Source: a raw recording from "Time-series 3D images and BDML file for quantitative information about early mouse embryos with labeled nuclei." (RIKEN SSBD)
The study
Fifteen living ICR mouse embryos with fluorescent histone H2B were imaged in 3D every 10 min for about 3.5 days, to develop a method for segmenting nuclei. Eleven carry H2B-mRFP1; four, including this one, carry H2B-mCherry and were imaged under different conditions.

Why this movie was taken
It is one recording of that collection, not chosen for any event. It shows one preimplantation embryo (Slc:ICR) in culture, imaged from the pronuclear stage by confocal fluorescence with a 20x oil lens; no treatment is recorded. Grey is H2B-mCherry, marking chromatin (nuclei, mitotic chromosomes, polar-body chromatin); cell outlines are unlabelled. There are 11 frames, 8 h 20 min apart, from 0 h to 83 h 20 min after imaging began (times inferred from file numbers; time since fertilisation unknown). Each is a maximum projection of 51 planes 2 µm apart, so nuclei can overlap. Whole divisions can fall between frames, and single nuclei cannot be reliably followed. Images were lightly smoothed and enlarged 4x to 0.2 µm per pixel; field 94 x 96 µm. Contrast is fixed (gamma 0.55, brightest spots clipped), without bleaching or drift correction.

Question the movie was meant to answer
Can nuclei be segmented in 3D over time, and what are their number, size, brightness and arrangement in each frame?

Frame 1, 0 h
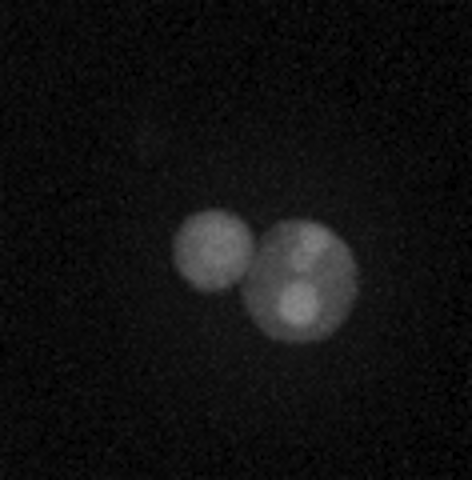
This is a one-cell mouse embryo some hours after fertilisation. The maternal and paternal genomes are still in separate pronuclei within a zygote roughly 70–80 µm across, whose cytoplasm and surrounding zona are unlabelled here. H2B-mCherry is incorporated into nucleosomes, so it reports where chromatin is and how tightly it is packed. Normally, the pronuclei replicate their DNA and move together. Their envelopes then break down, and the two genomes meet on the first mitotic spindle. Cleavage follows without growth, producing smaller cells that compact and form a blastocyst of trophectoderm and inner cell mass. The recording tests whether the nuclei can be segmented and counted through this sequence.

The zygote is now in interphase. Its two smooth, round pronuclei, about 16 and 23 µm across, carry diffuse label and lie next to each other in the projection, with no condensed chromosomes. In other mouse zygotes the male pronucleus swells to about 24 µm and the female to about 21 µm as they migrate (PMC7864974), so the larger one is near full size and probably paternal, although the label does not identify parentage. The compact round mass over it, about 8 µm across and over twice as bright as the rest of that pronucleus, is probably inside it: three sibling embryos show a similar body over a pronucleus at this stage. Its size fits a nucleolus precursor body; in other zygotes small ones fuse into one large body that tethers centromeres to its surface (PMC6101414) and carries a shell of heterochromatin (PMC7348780). The dimmer elongated patch may be further heterochromatin. A very faint body near the cell edge, about 33 µm from the pronuclei, is a better candidate for a polar body. Timing within the first cell cycle remains uncertain.

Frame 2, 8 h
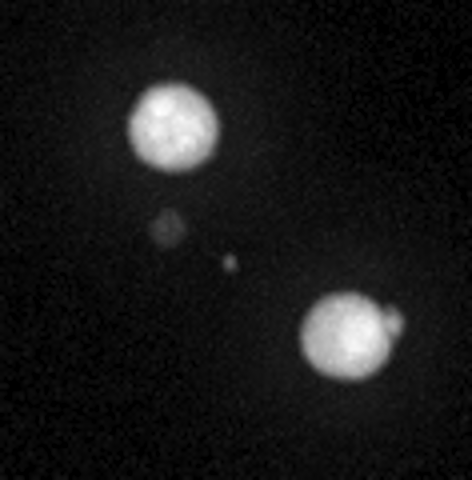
The embryo has completed its first mitosis and is now most likely at the two-cell stage. Unseen between frames, the pronuclear envelopes must have broken down and one spindle must have split the replicated genomes. Two smooth, round interphase nuclei of nearly equal size, each about 18 µm across, now lie some 54 µm apart in projection, too far for unfused pronuclei and as expected for sister blastomeres, although the boundary between them is unlabelled.

The nuclei are about four times brighter than the pronuclei. Each blastomere now holds both parental genomes in one nucleus, but that alone probably cannot explain the gain; H2B-mCherry was probably still being made and loaded into chromatin, especially during S phase. The brighter patches may be denser chromatin or overlap in depth.

The dim 7 µm body is probably polar-body chromatin and may be the faint body seen near the zygote's edge at 0 h. No bright compact 8 µm body is left outside the nuclei, as expected if that mass was within the pronucleus and was dismantled at mitosis. The smaller lobed body against one nucleus could be another polar-body remnant or a micronucleus, and the tiny spot between the nuclei a polar-body fragment or a micronucleus from a lagging chromosome.

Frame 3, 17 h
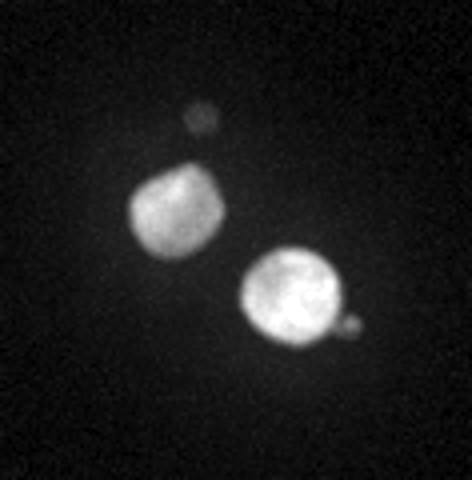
The embryo is still at the two-cell stage, and its blastomeres remain in interphase, with two decondensed nuclei and no chromosomes on a spindle. That is expected in mouse, where this second cycle lasts most of a day: a short S phase is followed by a long G2, and major zygotic genome activation occurs. H2B-mCherry does not report that transcription. The nuclei have grown from about 18 to 19–20 µm across, roughly a third more volume if spherical, consistent with continuing import and probably completed replication.

The nuclei now lie about 28 µm apart in projection instead of 54. Embryo rotation could foreshorten the gap, and the shifted polar-body-like chromatin fits this, but migration within the blastomeres could contribute. One nucleus is brighter, while the other is dimmer and angular. Greater depth could explain the dimming; the angularity may reflect local deformation of its envelope, and is not itself evidence of mitotic entry.

The tiny spot is no longer visible, perhaps overlapped by a nucleus or degraded, so its origin stays unresolved.

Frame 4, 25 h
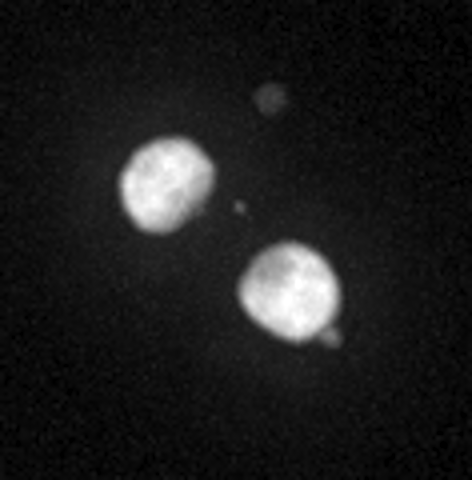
The embryo is still at the two-cell stage: neither blastomere has divided, and both nuclei remain decondensed at about 19–20 µm across. The growth seen before 17 h has levelled off, which fits a long G2 after replication, when the cell builds up the regulators needed for mitosis, although H2B-mCherry cannot identify G2 itself. This stage has now lasted at least 17 h, normal for mouse; a two-cell block, known in some cultured strains, cannot yet be excluded.

The formerly dim nucleus is now nearly as bright as its sister, which supports depth as the cause of its dimming. Its corners have smoothed, but it is still oval, about 1.2 times as long as wide, while its sister is nearer round. Its envelope therefore remains deformed, perhaps by the cytoskeleton or the shape of its cell, or the nucleus is tilted to the view. The darker patch in the other nucleus may be a chromatin-poor region around a nucleolar precursor body.

A tiny spot is again visible between the nuclei. If it is the same one, it was hidden rather than degraded. The dim polar-body-like chromatin has shifted about 14 µm, consistent with embryo rotation or polar-body movement.

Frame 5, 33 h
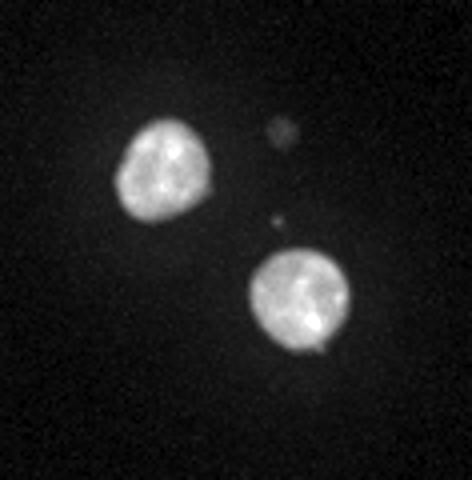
The embryo is still at the two-cell stage, and chromatin within its two intact nuclei has become more unevenly packed. The nuclei remain about 20 µm across, with no chromosomes on a spindle, but discrete bright foci now stand out against dimmer nucleoplasm. In other mouse embryos, pericentromeric heterochromatin gathers into chromocentres during the late two-cell stage, so these foci may be forming chromocentres. Early prophase condensation is possible, but no threads are visible. The general dimming could reflect bleaching or slower reporter supply, and need not mean loss of histone.

The stage has now lasted at least 25 h, longer than the usual 18–22 h or so. That makes delay or arrest more likely, perhaps from a culture-induced two-cell block or light damage holding the cells in G2, although the label cannot show which.

The single dark patch is no longer distinct, which weakens the case for one stable nucleolar precursor there. The tiny spot persists but has shifted about 8 µm, as has the dim polar-body-like chromatin, so its origin remains open.

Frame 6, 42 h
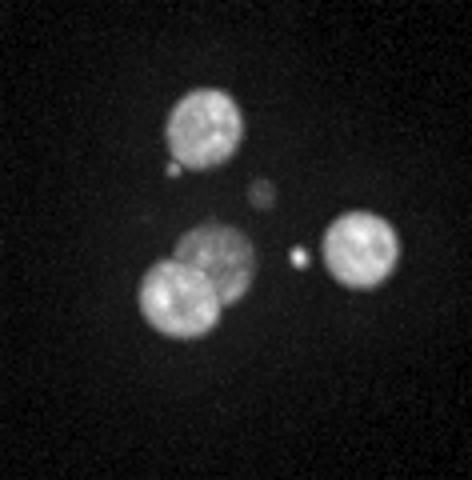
Both blastomeres have now divided, giving a four-cell embryo and ruling out permanent two-cell arrest. The second cycle still lasted at least 25 h, so delay remains plausible. Both mitoses fell between frames, so their order is unknown.

All four nuclei have already re-formed as smooth, decondensed interphase nuclei about 15–16 µm across. Each has roughly half the volume of its parent nucleus, so total nuclear volume is nearly conserved for now. That need not mean the parent nucleus was simply shared out: in other mouse embryos, nuclear size is set as the envelope re-forms, by the smaller volume of the cell and by a developmental programme that works even when cells are kept large (PMC4913252). Chromatin remains patchy, with brighter domains that may be chromocentres. The dim nucleus, partly overlapped by another, probably lies deeper, which would fit a tetrahedral four-cell packing.

A compact bright body about 4 µm across now stands clear of the nuclei. It may be polar-body chromatin previously hidden in projection; if so, the brightest focus at 33 h may not have been a chromocentre. The smaller body touching another nucleus could be a micronucleus or the earlier tiny spot displaced.

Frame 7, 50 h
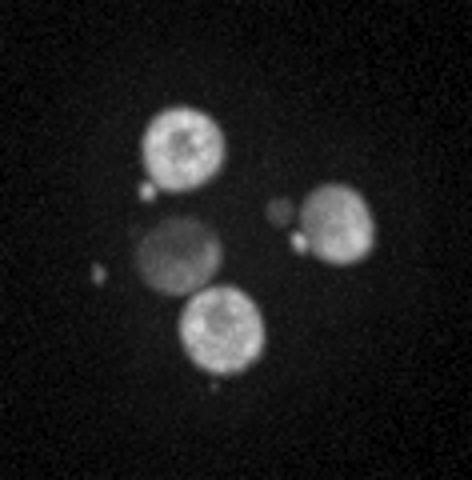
The embryo is still at the four-cell stage, with all four nuclei in interphase and no mitotic chromosomes. That fits the third cycle, which in mouse usually lasts about 10–14 h, so eight hours without division does not indicate arrest.

The two clearest nuclei have grown from about 16 to 17 µm, consistent with continued import and probably DNA replication. Each now has a darker central area surrounded by brighter chromatin. This is probably a nucleolus or its precursor, which excludes most DNA; in mouse, nucleoli mature and ribosomal RNA synthesis rises over these stages. The other two nuclei look dimmer and smoother, more likely from depth blur than chromatin loss. The projected arrangement has shifted, through embryo rotation or blastomere movement.

The small body beside one nucleus moved with it, favouring a micronucleus in that blastomere. The compact body stayed nearly still while another nucleus approached it, which suggests independence and fits polar-body chromatin. A new peripheral body and a fainter speck could be previously hidden fragments or additional micronuclei.

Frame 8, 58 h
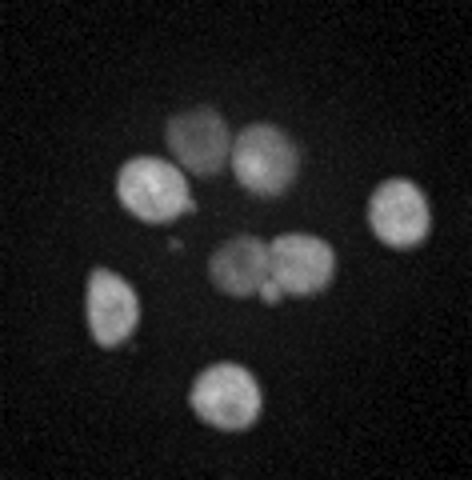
All four blastomeres have divided, taking the embryo to the eight-cell stage: eight nuclei can be counted, two of them overlapping in projection. All four mitoses fell between frames, so neither their order nor sister pairs can be read. The four-cell stage lasted between 8 and 25 h, which shows no sign of arrest.

The nuclei have already re-formed in interphase, mostly about 13 µm across instead of 17. Each has a little under half the volume of a grown parental nucleus, as expected when nuclei re-form smaller in smaller cells; because the comparison is between grown and recently formed nuclei, it does not show that nuclear material was only shared out. Chromatin looks smoother, perhaps because chromocentres and nucleoli are still reassembling after mitosis. Bleaching or dilution of H2B-mCherry may contribute to the dimming.

One outer nucleus is teardrop-shaped, probably deformed by cytoskeletal forces or cell shape. In mouse, eight-cell blastomeres soon compact and polarise, but unlabelled outlines hide this.

A small body between the overlapping nuclei and a bump on another could be micronuclei or polar-body fragments; mitosis has broken the continuity needed to link them to earlier bodies.

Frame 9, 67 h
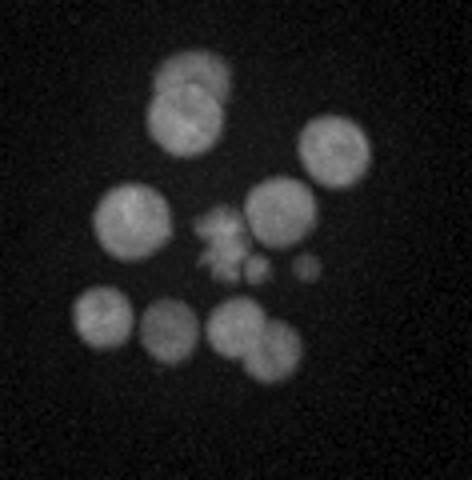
The eight-cell embryo has begun its fourth round of cleavage, and its blastomeres are now dividing asynchronously. Nine interphase nuclei accompany one irregular, branched chromatin mass about 16 µm long with no smooth nuclear outline, most likely a cell in prometaphase with its chromosomes being gathered by the spindle. This is the first mitosis caught in the act; fragmentation of a dying nucleus is possible, but would more typically give compact, rounded pieces.

Four clustered nuclei are only about 12 µm across and five are about 14–15 µm. The simplest count is five undivided cells, one dividing and two already divided, giving ten cells. The undivided nuclei have rounded and grown, consistent with import and replication.

In other mouse embryos, this round yields the first inside cells, but depth and outlines are missing here. The two round bodies, about 5–6 µm across, may be polar-body chromatin or micronuclei; the one beside the mitotic chromosomes might instead be chromatin left off the spindle.

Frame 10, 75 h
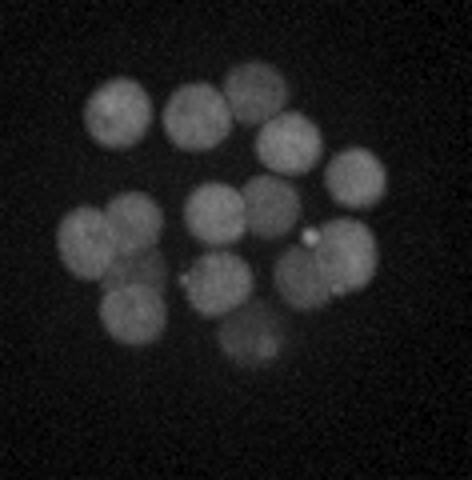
The embryo has now all but completed its fourth cleavage and is at about the 16-cell stage. Fifteen nuclei can be distinguished, all in interphase; a sixteenth may be hidden in projection, or one cell may not yet have divided. The branched chromatin mass has gone and no comparable debris remains, which supports prometaphase over cell death. The other divisions fell between frames.

Most nuclei are about 12–13.5 µm across, smaller than the earlier undivided 14–15 µm nuclei but more than half their volume, so they have probably grown since mitosis. Two oval nuclei nearly 15 µm long could be undivided, deformed or overlapping others. The general dimming may reflect bleaching, reporter dilution or depth.

In other mouse embryos, this stage is a compacted morula with its first inside cells. Several nuclei lie centrally here, but projection cannot show that they are enclosed, and no cavity is evident.

The compact bright body, about 4 µm across, is probably polar-body chromatin; the smaller specks may be fragments or micronuclei from these mitoses.

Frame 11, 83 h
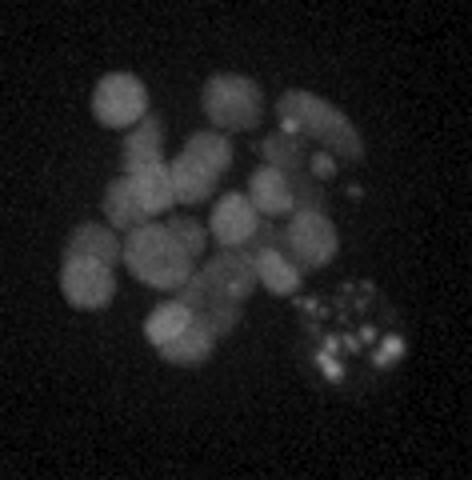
The embryo is well into its fifth cleavage: at least 20 nuclei can be distinguished, with more probably hidden by overlap. Many are now only about 9–11 µm across instead of 12–13.5, roughly half the volume, as nuclei keep re-forming smaller in each smaller cell. These mitoses fell between frames.

One cell beside the main group has probably died. Its chromatin is broken into some 18 compact, round pieces, several very bright, scattered across about 20 µm, as expected when apoptotic chromatin condenses and fragments, unlike the branched mass at 67 h. Faint H2B-mCherry also fills a bounded round area about 22 µm across around the pieces, which fits a single blastomere whose nuclear compartment has been lost, and makes debris from several cells less likely. A failed mitosis that scattered its chromosomes would also release the label into the cytoplasm, so it remains possible; light damage or chromosome errors could be the cause.

One peripheral nucleus has become a curved crescent about 20 µm long. Its cell is probably stretched and flattened, like trophectoderm. In other mouse embryos, cavitation begins around now, but unlabelled fluid and outlines leave a blastocoel unproven, and position alone cannot identify inner cell mass.

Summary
Cleavage divides one large zygote into progressively smaller cells. Each cycle replicates the DNA, separates it on a spindle and rebuilds interphase nuclei, whose chromatin H2B-mCherry reports. The embryo began with two pronuclei (0 h), the larger probably holding a nucleolus precursor body, and had two nuclei by 8 h. It then stayed at the two-cell stage through 33 h, the period in which mouse embryos normally undergo major genome activation and a long G2. It had four nuclei at 42 and 50 h, and eight at 58 h. By 67 h the cycles had drifted apart: one cell was probably in prometaphase while small and large interphase nuclei coexisted. About 15 nuclei were visible at 75 h and at least 20 at 83 h. Nuclear diameter fell from about 20 µm at the two-cell stage to 9–11 µm in many cells. By 83 h one cell had probably died, its chromatin in pieces and its label spread through the cell, and a crescent-shaped nucleus suggested a stretched outer cell. Compaction, inside cells and a blastocoel were not established.

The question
The movie answers it partly. Counts are clear from 0 to 58 h: two (first pronuclei, then sister nuclei), four, then eight. At 67 h there are nine nuclei plus one mitotic mass. Counts of about 15 (75 h) and at least 20 (83 h) are minima because nuclei overlap. Size is readable for isolated nuclei. Brightness rises about fourfold between 0 and 8 h and is lower later, but depth, bleaching and reporter supply prevent reading it as histone content. The nuclei change from a pair to a crowded cluster, with true 3D arrangement lost in projection. These frames show segmentation targets and difficulties, including extranuclear chromatin and fragments, but do not test 3D segmentation or tracking.

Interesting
1. Total nuclear volume rises despite the lack of expected embryo growth. Assuming spheres, mature nuclei sum to about 8,400 µm³ at two cells, 10,000 at four and perhaps 17,000 near sixteen. This agrees with other mouse embryos, in which the nucleus takes up a growing share of the cell at each stage, its size being set mainly as it re-forms after mitosis, by cell size and a developmental programme (PMC4913252). Confidence in the trend is moderate, in the values low, since blur and selected nuclei bias them. Test: segment the full stacks and label membranes.

2. The two-cell stage lasted at least 25 h, yet later cleavages continued. The other three H2B-mCherry embryos had all begun their second cleavage by 33 h, and all had more than eight nuclei or mitotic figures at 58 h, when this one had eight. This suggests a delay particular to this embryo, perhaps from its quality or light sensitivity, more than a general culture block; confidence is moderate, since the frames are 8 h apart. Test: time mitoses in the 10-min data and vary light dose, with unimaged controls.

3. Small chromatin bodies persist outside nuclei, and fragmented chromatin appears at 83 h. A dim body about 6–7 µm across, followed from 8 to 50 h, is probably a polar body; some smaller ones may be micronuclei from missegregation. In other mouse embryos, those that formed micronuclei by the third mitosis often failed to reach blastocyst (29% did, against 96% with normal segregation; PMC6972754), but here the link to the dying cell is speculative. Test: trace fragments backwards, label lamin and centromeres, and stain for cleaved caspase-3.

